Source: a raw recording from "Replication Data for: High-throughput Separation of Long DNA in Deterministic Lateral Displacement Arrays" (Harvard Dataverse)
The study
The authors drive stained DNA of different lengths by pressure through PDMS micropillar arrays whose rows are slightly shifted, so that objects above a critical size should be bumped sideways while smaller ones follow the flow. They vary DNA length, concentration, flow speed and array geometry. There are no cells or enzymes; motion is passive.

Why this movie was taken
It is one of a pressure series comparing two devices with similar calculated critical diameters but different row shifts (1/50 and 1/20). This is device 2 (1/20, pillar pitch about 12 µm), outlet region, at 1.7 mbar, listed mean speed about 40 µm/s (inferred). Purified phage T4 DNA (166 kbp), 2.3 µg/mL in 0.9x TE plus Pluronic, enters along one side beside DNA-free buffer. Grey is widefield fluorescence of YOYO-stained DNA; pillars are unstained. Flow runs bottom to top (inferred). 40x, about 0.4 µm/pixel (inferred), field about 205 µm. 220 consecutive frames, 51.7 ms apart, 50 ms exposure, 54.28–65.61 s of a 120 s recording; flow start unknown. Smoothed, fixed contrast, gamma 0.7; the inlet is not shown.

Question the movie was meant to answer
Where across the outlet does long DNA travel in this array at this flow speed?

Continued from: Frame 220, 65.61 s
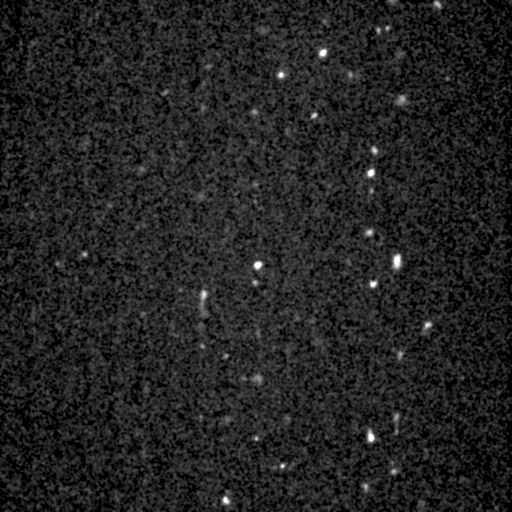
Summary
Pressure-driven flow carries long, flexible T4 DNA through pillar rows, alternately pulling chains open and letting flow compression and entropic recoil gather them. DNA moves at about 30 µm/s level with the pillars and about 10 µm/s midway between rows, roughly 20 µm/s overall. Chains draw out in the gaps and gather or spread between rows (54.95–56.30, 59.04 s), so row position largely sets deformation. Past the last row, DNA slows to 10–15 µm/s, and pairs of lanes converge because neighbouring gaps open into one wider outlet channel (56.71, 60.49, 63.13 s).

A bright object entering by 60.49 s separates into at least two bodies by 63.13 s, so it was probably a clump. At 64.58 s a chain briefly opens into a ring-like shape, and at 65.04–65.51 s its neighbour lags, then draws out. Some DNA parks between rows, beside or behind pillars, for one to several seconds; many of these objects later rejoin the flow (59.04, 60.49, 63.13 s). Whether some paired spots were one chain remained unresolved.

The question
Largely answered for position. The field spans the array from wall to wall. About 80% of the bright DNA signal crosses in seven neighbouring gap columns, roughly 45–87% of the way from the left wall, broadly spread rather than focused. A bright lane farther left carries DNA late on (64.06, 65.61 s), and faint DNA reaches the full width. In recordings of the same outlet at 100 and 500 mbar, DNA instead runs in a few narrow streams near the left wall, so its position depends strongly on flow speed. If the left is the bumped side, DNA at 1.7 mbar is mostly not bumped, but the inlet side is not shown.

Bumping cannot be read from local paths. Nearly all long tracks keep one gap column, and those columns fan slightly outward here instead of slanting uniformly by 1/20, so sideways shifts of 0–2 µm are not a test. At least one faint object changed lanes through the space between two pillars (60.49 s).

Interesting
1. Chains stretch and gather once per row, about every 0.5 s. Their effective size may therefore vary within each row, with shape carried over between rows. I am confident of the cycle, less of its effect on sorting. Test: align each molecule's length to pillar positions across pressures and DNA lengths.

2. DNA can leave its stream and park between two pillars of one column, then return to its lane or, at least once, exit into the next. This slack space may be where slow DNA changes lanes. Sure of the holding and release, unsure whether slow crossflow or diffusion moves it. Test: count lane changes against pressure and DNA length, and compare with simulated streamlines.

3. The bright clump came apart, and its pieces kept changing spacing. The array may disentangle weakly associated DNA, which would alter apparent size during transit. Loss of a clump is fairly likely; overlapping molecules or a dim strand remain possible. Test: mix two dye-labelled DNA populations, follow total intensity and vary concentration.

